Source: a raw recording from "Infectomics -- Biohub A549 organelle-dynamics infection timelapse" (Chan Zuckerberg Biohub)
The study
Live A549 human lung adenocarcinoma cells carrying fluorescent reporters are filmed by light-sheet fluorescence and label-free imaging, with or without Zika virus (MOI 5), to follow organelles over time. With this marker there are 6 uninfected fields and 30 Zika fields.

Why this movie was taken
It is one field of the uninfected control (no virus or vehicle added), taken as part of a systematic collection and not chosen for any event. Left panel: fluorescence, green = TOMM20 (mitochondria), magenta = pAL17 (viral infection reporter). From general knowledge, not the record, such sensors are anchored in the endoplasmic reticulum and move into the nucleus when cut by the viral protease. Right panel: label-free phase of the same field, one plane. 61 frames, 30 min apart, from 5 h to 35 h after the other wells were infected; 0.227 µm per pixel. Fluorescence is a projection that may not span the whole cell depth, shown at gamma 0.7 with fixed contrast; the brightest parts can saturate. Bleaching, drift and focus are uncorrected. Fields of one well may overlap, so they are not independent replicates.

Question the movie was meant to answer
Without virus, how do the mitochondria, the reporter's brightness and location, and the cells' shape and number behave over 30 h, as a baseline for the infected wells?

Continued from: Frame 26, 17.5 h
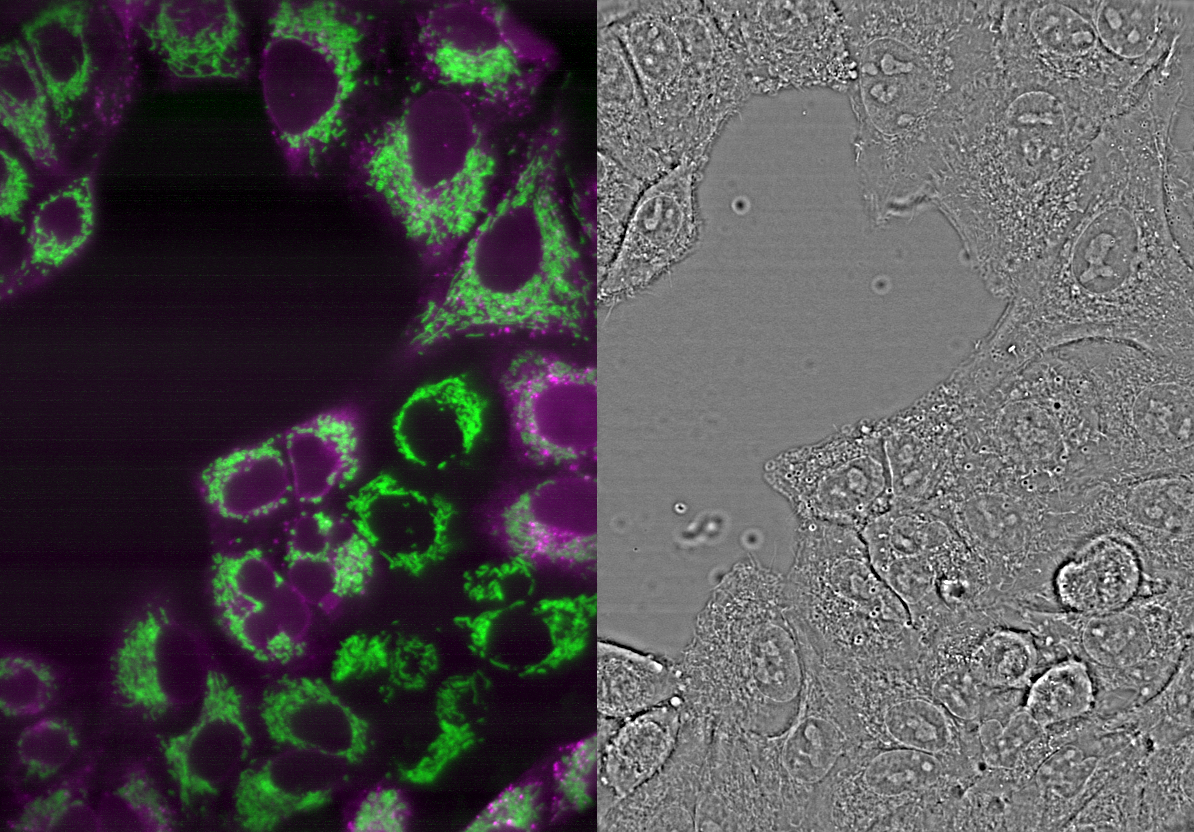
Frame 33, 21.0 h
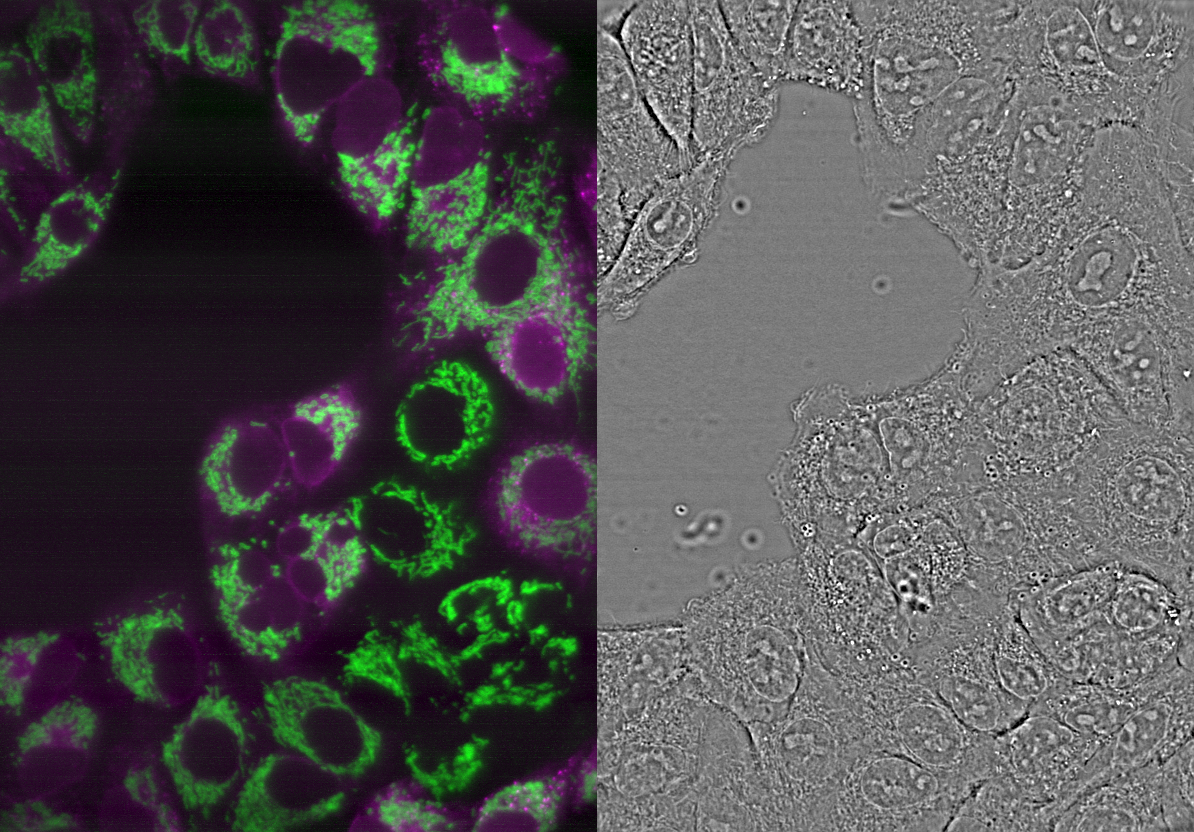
The division burst continues around the gap, which narrows only slowly, from about 5,700 to 4,900 µm². At its edge, the tapered cell, which expresses pAL17, began losing its smooth nuclear outline at 18.0 h, probably as the envelope broke down. By 18.5 h it had rounded on retraction fibres with mitochondria in a pinched mass, and by 19.0 h two daughters lay side by side. Their mitochondria then moved from around the nuclei to the gap-facing side. Another cell at the top of the gap was round at 19.0 h and had become two daughters by 20.0 h.

The TOMM20-only cell rounding at 17.0 h stayed round through 19.0 h and had divided by 19.5 h, a slow mitosis of two hours or more. The TOMM20-only neighbour below it was flat at 18.5 h, round at 19.0 h and also divided by 19.5 h. In their four daughters the mitochondrial fragments have become long curved strands, probably through renewed fusion.

A bright pAL17 cell at the field edge also rounded and was smaller afterwards, probably one daughter, with the other out of view. Signal again fills its nuclear area, as before rounding, so bright nuclear-area pAL17 belongs to the uninfected baseline.

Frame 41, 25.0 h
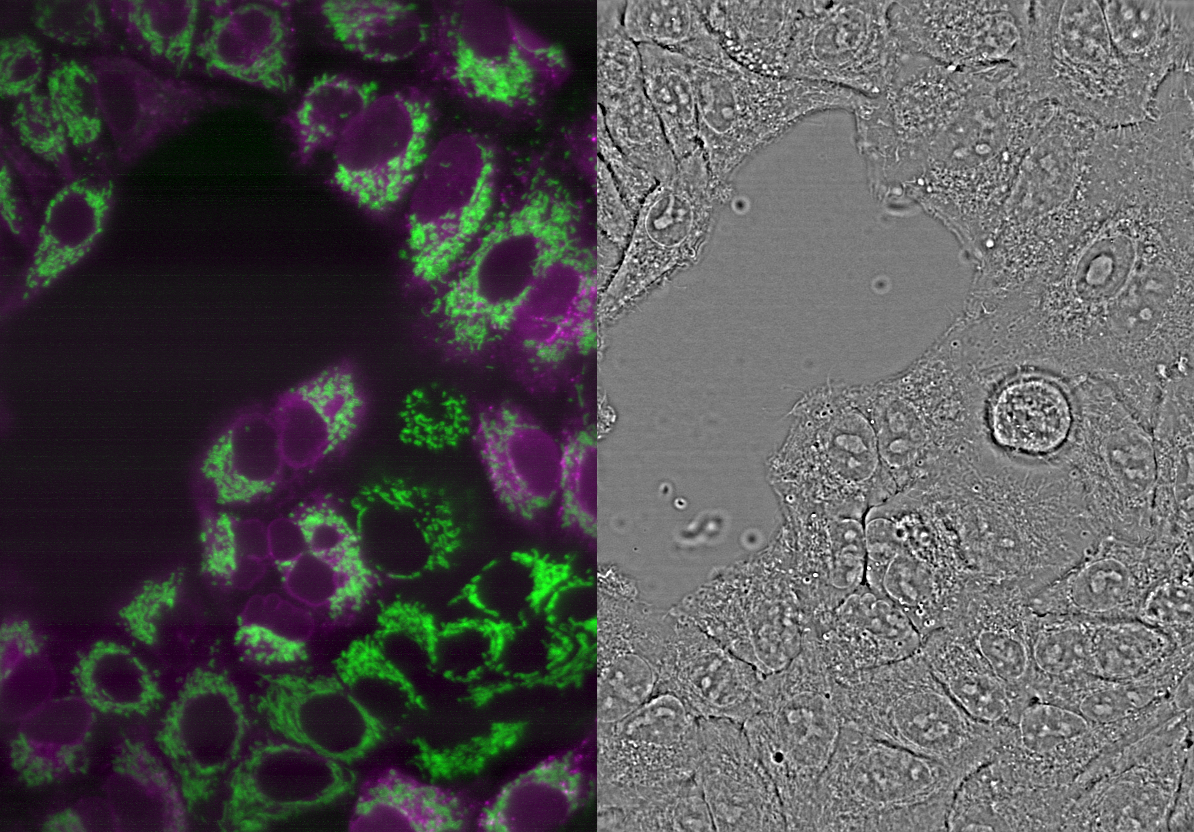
The division burst reaches the bright reporter cluster. Its lower-left cell, beside the still-undivided multilobed cell, was a pinching two-lobed body with broken mitochondria at 21.5 h, and by 22.0 h two daughters had formed. Their mitochondria moved from partial rings to caps on opposite outer sides. By 25.0 h pAL17 outlines lobes in their nuclear areas, so the lobed pattern re-forms after mitosis, perhaps because chromatin segregated unevenly.

A bright pAL17 cell near the opposite edge of the field rounded at 21.5 h, was in anaphase at 22.0 h and was two cells by 22.5 h. Its reporter was patchy during rounding, then resumed the baseline mix of cytoplasmic and nuclear-area signal. A gap-edge cell at the lower corner rounded and divided between 22.5 and 23.0 h; its daughters are spreading into the gap.

The upper island divides too: a TOMM20-only cell there pinched in two at 21.5 h, another had given two ringed daughters by 24.5 h, and the cell that had sent out the lamella at the top of the gap showed a clear metaphase plate at 24.5 h and had divided by 25.0 h. The TOMM20-only ring cell of the lower island rounded by 24.5 h and is still round, its ring now scattered fragments, probably in mitosis. The gap remains open.

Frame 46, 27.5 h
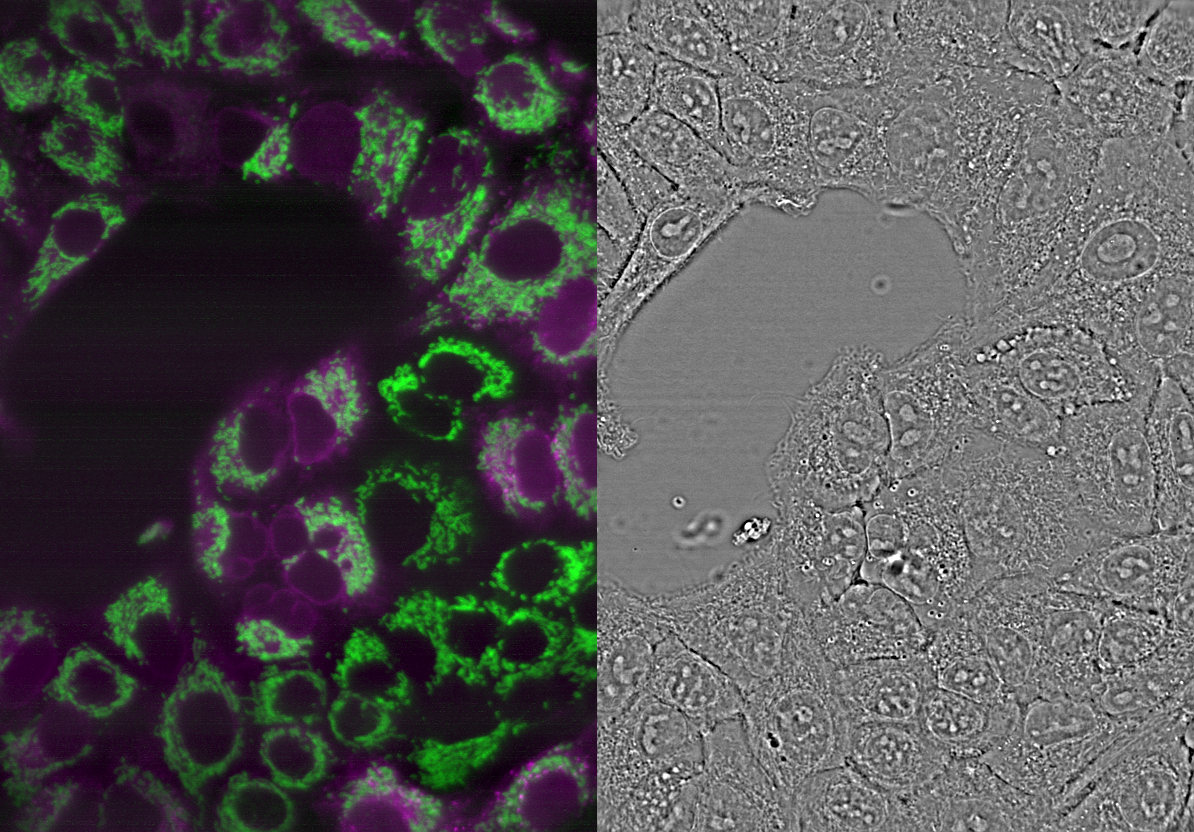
The TOMM20-only cell that was round at 25.0 h has divided, confirming mitosis. At 25.5 h its surface bulged into large blebs, probably from cortical contraction during cytokinesis; dying cells also bleb, but two ringed daughters by 26.0 h argue against death. As they flattened, the TOMM20 rings became thick, outward-facing arcs, again consistent with mitochondria reorganising as daughters respread.

Two TOMM20-only neighbours in the lower island divided about half an hour apart: one was round at 26.0 h, the other at 26.5 h. By 27.0 h they had left four compact cells with mitochondrial rings. In the upper island, a bright pAL17 cell lost its nuclear outline by 26.0 h, while its edges pulled in, and was two cells by 26.5 h.

The top of the gap is closing as its edge advances steadily. Two adjoining pAL17 cells now line that end, the smaller a daughter of the division completed there at 25.0 h; in the larger, the nucleus leads and mitochondria trail. A refractile, TOMM20-positive body at the gap's lower edge is probably a drifting cell fragment, source unseen. pAL17 shows no clear new nuclear accumulation.

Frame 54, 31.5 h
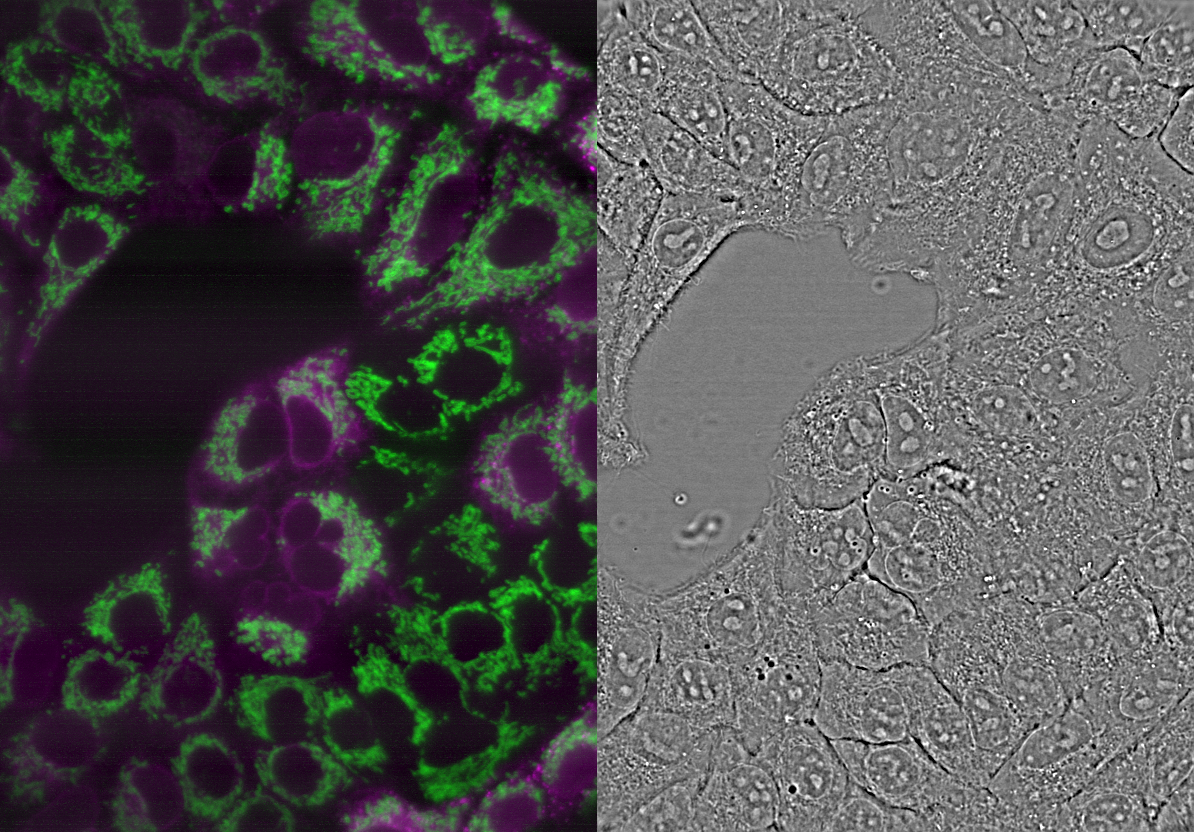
The uninfected cells keep dividing while the gap narrows, from about 3,600 to 2,600 µm². The TOMM20-only cell beside the multilobed cell rounded by 29.5 h, its arc first closing into a ring and then breaking into scattered pieces. Two daughters were present by 30.0 h and have flattened so far that their mitochondria now form separate, loose patches. In the lower island, a cell with little pAL17 lost its nuclear outline by 28.5 h while still flat and was pinching in two at 29.0 h, with separated chromatin; both daughters had respread by 29.5 h with TOMM20 around their nuclei. Two pAL17 cells at the field edge were also round at 28.5 h and had divided by 29.0 to 29.5 h. Their reporter was patchy while rounded and then refilled the nuclear areas, as before division.

The TOMM20-only daughters formed at 26.0 h turned their outward-facing arcs into nearly closed rings by about 30.0 h, so that post-division polarity is temporary.

At the top of the gap, a lamella pushed out from 30.0 h, probably by actin assembly. In the pAL17 cell behind it, mitochondria that lay beside the nucleus now extend toward the gap, probably along microtubules. The multilobed cell remains undivided, with its lobes still outlined by pAL17, and no cell shows clear new nuclear accumulation.

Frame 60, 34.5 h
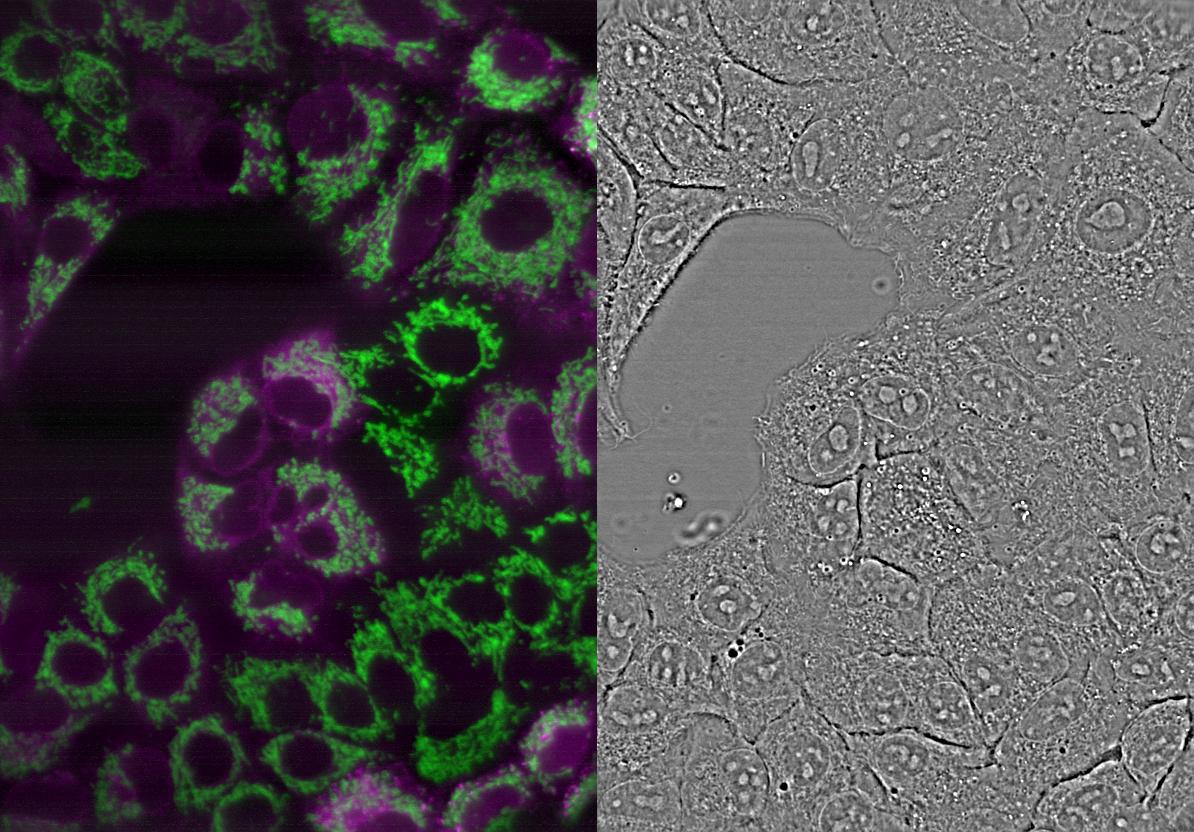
The uninfected cells spend this interval spreading and rearranging their mitochondria; no cell clearly rounds up and divides, so the burst has paused, at least in view. The gap narrows a little more as the sheet fills its pointed corner and advances from below, probably by lamellar actin assembly, but it has hardly changed since 33 h, at about 2,350 µm². On the opposite side, the edge cell keeps its tapered spindle shape and smooth, gently concave free edge, suggesting sustained actomyosin tension.

In the large ringed cell near that closing corner, mitochondrial strands reaching toward the gap have mostly drawn back into an even collar by 34.5 h, so this polarity is temporary too. One TOMM20-only daughter formed at 30.0 h has regathered its sparse mitochondria into a dense cluster; its apparent sister's remain loose.

In the reporter cluster, the upper pair has shifted and one nucleus has turned from upright to transverse, its mitochondria now lying over one side. The multilobed cell's mitochondria have spread from one flank around its lobes. At 34.5 h its nucleoli and nuclear borders have faded in phase although pAL17 still outlines shrunken lobes, perhaps the first sign of mitotic entry. pAL17 shows no clear new accumulation.

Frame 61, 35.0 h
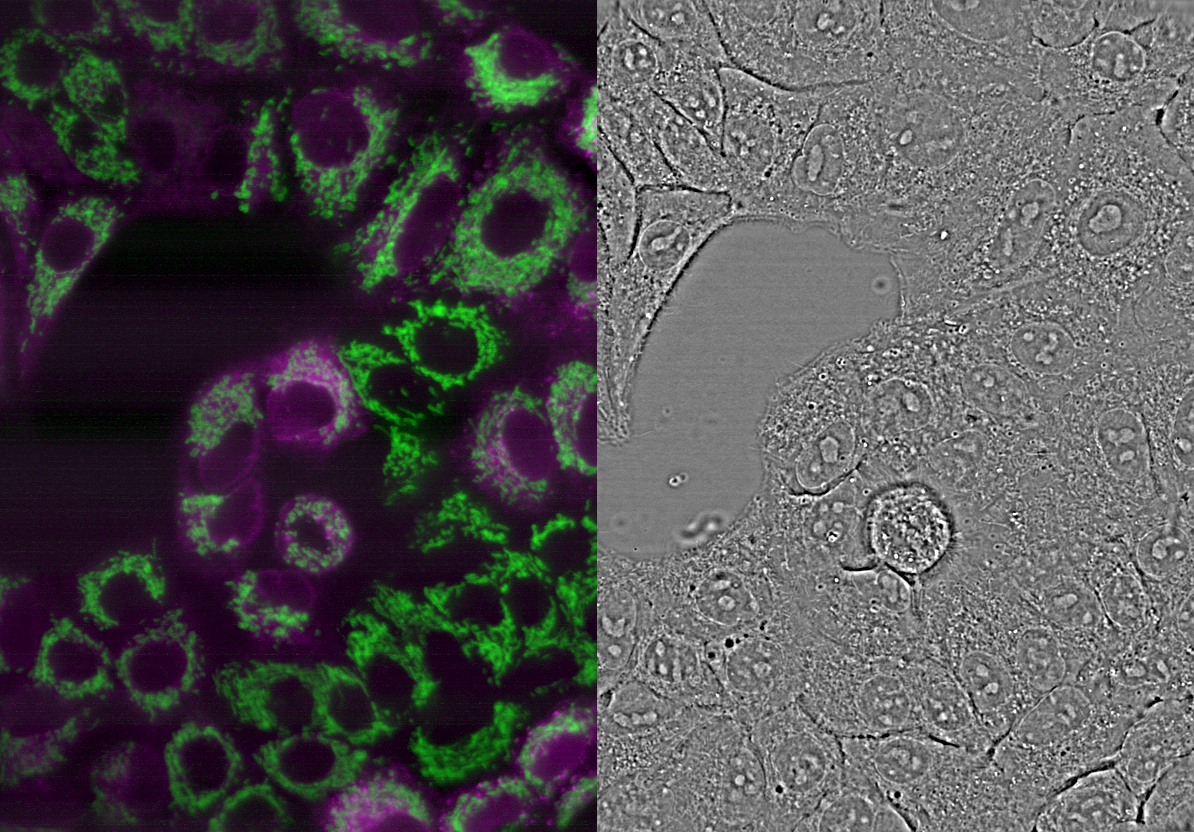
The multilobed cell, undivided throughout, has now probably entered mitosis, so the pause in division was brief. Within half an hour it changed from flat to spherical, leaving a thin strand to the substrate. In other cells, cortical actomyosin and osmotic swelling drive such rounding. Its mitochondria broke into short pieces around a cleared centre, as in earlier divisions, and the pAL17 outlines of its lobes disappeared, consistent with nuclear-envelope breakdown. Its reporter is now patchy around the rim, without bright nuclear-type accumulation. Death could also round a cell, but the smooth surface without large blebs favours mitosis. The movie ends before division, so whether its lobed nucleus segregates evenly or through a multipolar spindle remains unknown.

The neighbouring sheet stays joined, and the gap remains open with little further advance. Across these 30 h, uninfected cells divided, migrated and repeatedly fragmented or repositioned mitochondria, while nuclear-area pAL17 varied between cells; none of these alone indicates Zika infection.

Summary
Uninfected A549 cells in this field behaved as a growing epithelial sheet: they crawled into open space, joined neighbours and kept dividing. At 5 h two islands faced a gap. A migrating cell crossed part of it, probed with tense arms at 8.5 h, then spread as one lamella, and the islands had sealed there by 13 h. Open area in view fell from about 10,600 to 2,300 µm² but had not closed at 35 h. More than twenty divisions were seen from 5.5 h to 30 h, nearly all after 14 h, and no cell clearly died. In division, cells rounded, some only briefly, and their TOMM20-labelled mitochondria broke into short pieces, probably by the Drp1-driven fission known from other cells [PMC7998912]. Daughters respread and rebuilt rings, arcs or strands, and interphase cells also moved mitochondria as they changed shape. pAL17 passed to daughters and kept its mixed cytoplasmic and nuclear-area pattern while dimming overall. At 35 h the multilobed cell rounded, probably entering mitosis.

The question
The movie answers partly. It is clear on shape and number: cells rounded transiently, spread, and visibly increased (5.0, 17.5, 27.5 and 35.0 h), though field edges and migration prevent an exact count. Mitochondria ranged from dense masses to rings, arcs and networks (5.0, 8.5 and 27.5 h), fragmenting in mitotic cells (17.5 and 35.0 h). pAL17 filled many nuclear areas from the start, with no clear later accumulation; one Zika field examined the same way gained many bright, smooth nuclei by about 17 h, so such a shift would have been detectable. The brightest pAL17 fell to about 40% of its 5 h level by 17.5 h and to about a third by 27.5 h. The brightest TOMM20 also fell, to roughly 60% or less by 27.5 h, and two other control fields of this well dimmed similarly. Shared dimming suggests bleaching, but focus, dilution by growth or falling expression could contribute. Projection leaves true nuclear location uncertain. One field cannot give the baseline's spread or establish how infection differs.

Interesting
First, the multilobed cell kept its lobes from early frames to about 34.5 h, and its neighbour, also lobed, divided by 22.0 h into daughters whose nuclei looked lobed again by 25 h. Abnormal segregation may re-form such nuclei. I am confident of the lobes, but not the cause. Chromatin, lamin and centrosome labels with faster imaging would test it.

Second, dense mitochondrial masses at 5 h lay in bright pAL17 cells and loosened as the reporter dimmed, even in the undivided multilobed cell. High ER-reporter expression may disturb mitochondria, or saturation and bleaching, which affect TOMM20 too, may create the link. Confidence is low. Titrating expression, with reporter-free controls and calibrated exposure, would test it.

Third, several daughter pairs placed mitochondria on one side, often facing away from the sister (23.0 and 27.5 h); one pair later regained nearly closed rings. Microtubule rebuilding could cause this. I am moderately confident of the pattern, less of the cause. Tubulin labelling, mild nocodazole after division, and scoring many pairs would test it.

